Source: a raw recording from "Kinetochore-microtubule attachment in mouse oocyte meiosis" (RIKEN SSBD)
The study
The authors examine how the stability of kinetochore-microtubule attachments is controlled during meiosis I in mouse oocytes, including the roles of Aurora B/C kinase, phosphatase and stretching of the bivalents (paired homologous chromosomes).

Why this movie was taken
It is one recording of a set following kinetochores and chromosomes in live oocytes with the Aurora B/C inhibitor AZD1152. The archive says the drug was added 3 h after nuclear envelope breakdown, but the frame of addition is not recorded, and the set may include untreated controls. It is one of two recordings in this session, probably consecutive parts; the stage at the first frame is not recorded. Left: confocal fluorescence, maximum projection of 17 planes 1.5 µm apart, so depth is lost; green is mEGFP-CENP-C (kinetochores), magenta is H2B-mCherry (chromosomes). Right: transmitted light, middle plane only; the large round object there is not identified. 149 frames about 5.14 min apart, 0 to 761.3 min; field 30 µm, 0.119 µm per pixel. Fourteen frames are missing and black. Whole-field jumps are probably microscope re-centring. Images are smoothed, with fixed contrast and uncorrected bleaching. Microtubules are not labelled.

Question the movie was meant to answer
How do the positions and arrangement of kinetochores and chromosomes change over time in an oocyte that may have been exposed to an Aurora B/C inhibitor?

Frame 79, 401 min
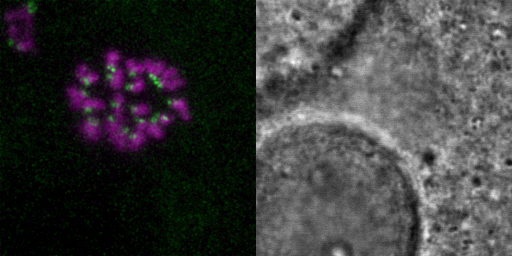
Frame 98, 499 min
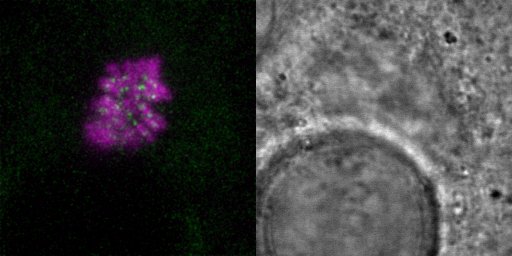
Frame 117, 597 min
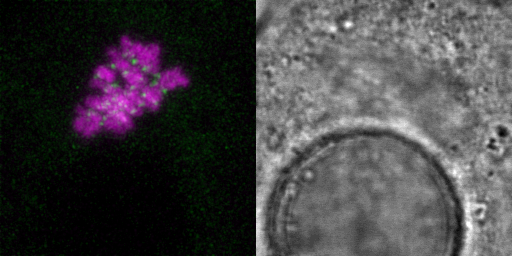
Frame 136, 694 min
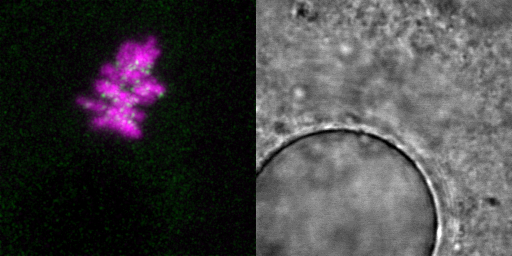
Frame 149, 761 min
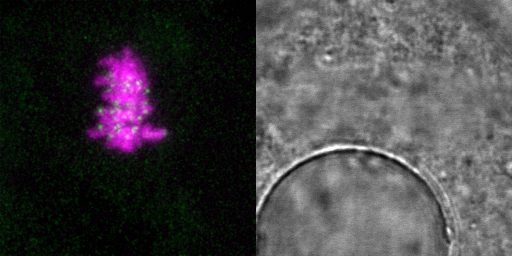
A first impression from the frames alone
MEGFP-CENP-C on the retained set drops in a step at the meiosis I to II transition. Seen: CENP-C spreads over the packed chromatin from about 303 to 350 min, then total signal on the set falls by about half between 350 and 365 min and stays low while the chromosomes remain condensed. Steady bleaching does not predict a step. Inference: CENP-C binding changes when Cdk1 activity falls and rises again. The spread pool could be non-centromeric chromatin binding that is released when the meiosis II state is set up. The probable polar-body set keeps clear foci at 386 to 401 min and gives a sister set with the same imaging history. Overlap, depth and packing still affect the amount.

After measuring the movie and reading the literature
Kinetochore protein briefly coats chromosomes between meiotic divisions
In the one mouse oocyte filmed through this step, a tagged kinetochore protein (CENP-C) spread over the chromosomes kept by the egg as the first division ended and left them within about 20 minutes as the second division's state was set up; why it does so was not tested.

Untested first: no kinase was measured, no endogenous protein stained, and there is one filmed exit from meiosis I. One measurement goes against a cell-wide switch: fragments of the departing chromosome set at 298 min carry little green (0.017, H2B 0.20) while the retained set carries 0.183 (H2B 0.27). They may lie at the edge of the imaged depth.

After anaphase I a mouse oocyte goes straight into meiosis II without an interphase nucleus. In this oocyte (1 of 1) tagged CENP-C is mostly in kinetochore dots until metaphase I. At about 288-303 min, as homologues separate, green spreads along the chromosomes before they pack: off-focus signal goes from 0.037 to 0.121 while off-focus H2B falls slightly. The total on the retained set then drops from 1007 at 350 min to 478 at 370 min.

H2B rises over the same frames, and frames with the same area and H2B differ more than twofold in CENP-C. Chromatin pixels matched for H2B go from 0.092 to 0.012. The images are smoothed maximum projections, so sums are not amounts and packed frames are least reliable; the open-set and matched frames argue that projection did not make the effect. Most of the loss is in the coat. The dots' summed signal is similar at f69 and f73 (172, 167), but it is lower in f74-75 (89, 134), and single dots dim from 9.2 to 6.6, so some kinetochore loss or sister splitting is possible. The first reader's step is confirmed, but the spread starts at anaphase, and the probable polar-body set gives no contrast.

The other three oocytes stop before anaphase. In 3 of 3 a similar coat appears at nuclear envelope breakdown, absent in the intact nucleus; it fades almost fully in two and partly in the third. By the archive's timing these precede AZD1152 (inference).

A simple reading is that CENP-C binds chromatin in general until full M-phase phosphorylation removes it. The intact low-Cdk1 nucleus lacks a coat, which requires poor nuclear entry, and cytoplasmic green does not track the coat consistently. Overexpression and changes in chromatin remain open.

The source paper could not be opened; its abstract does not touch this. The nearest opened paper, in chicken cells, shows cell-cycle control of CENP-C mobility and Cdk1-favoured CENP-A binding (PMC8942963); the chromosome-wide coat in oocytes is what is left as new. Decisive tests: endogenous CENP-C in untreated oocytes 5-60 min after anaphase I, raw stacks with both sets, and timed Cdk1 inhibition in late prometaphase I.

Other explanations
(a) Overexpression: the coat exists only because tagged protein saturates centromeres. Untested; about 50%, compatible with the main explanation.
(b) Maximum projection or packing: could enlarge the coat at 314-340 min, when the set is packed and dots crowd. It does not explain open-set frames at 298-303 min, frames matched for area and H2B or H2B-matched pixels. The projection is not additive, so sums are not amounts, and smoothing plus clipped dark pixels make small values uncertain. About 7% as main cause.
(c) Depth, bleaching, laser or gain: H2B rises, cytoplasmic green does not fall during the step, dots persist. Under 5% as main cause; depth may explain the sister fragments.
(d) H2B bleed-through: at equal H2B green varies more than tenfold. Excluded.
(e) Import into a transient telophase nucleus: the coat follows chromatin and no envelope is seen in transmitted light, middle plane only. About 7%.
(f) AZD1152: by the archive's timing the breakdown coats precede the drug (inference), but the exit event has no untreated example. About 20% as modifier.
(g) Changed chromatin rather than changed CENP-C: untested, about 20-25%.
(h) Loss partly from kinetochores: not excluded, as per-focus intensity also falls.

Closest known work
Nearest opened: PMC8942963 (passages): chicken DT40; CENP-C mobile in interphase, immobile in mitosis, CDK1 phosphorylation favouring CENP-A binding. Same: cell-cycle control of CENP-C binding. Left as new: chromosome-wide coat, its gain and loss around meiosis I exit, oocyte. The Watanabe 2019 paper it cites could not be opened.
PMC13679647 (passages): mouse oocytes, mRNA-driven mNeonGreen-CENP-C live. Same system and probe type; passages read report kinetochore localisation and CENP-A/CENP-B dependence, no transient coat. Its videos and all its figures were not seen.
PMC10721191 (passages): Drosophila oocytes; dynamic prophase CENP-C, and CENP-C on chromatin when CID is ectopic. No exit event.
PMC4412405 (abstract only): C. elegans GFP::CPAR-1 lost at anaphase I. Loss, not gain then loss.
PMC3093364 (abstract only): Drosophila CENP-C halves per division.

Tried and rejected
Bleaching, laser or gain change, bleed-through and projection packing were tested and rejected as main causes. The polar-body set was rejected as a retained-signal control. A per-kinetochore comparison of meiosis I and II was not relied on, because fused sisters split and detection is incomplete. G/R ratio alone was not used, because compaction lowers projected H2B. Cytoplasmic green was dropped as evidence for pool exchange, because it also changes when no coat is present and the field geometry changes. Whether the sister fragments at 298 min are truly uncoated or only out of depth was not resolved. All 10 searches were used (a check refused).

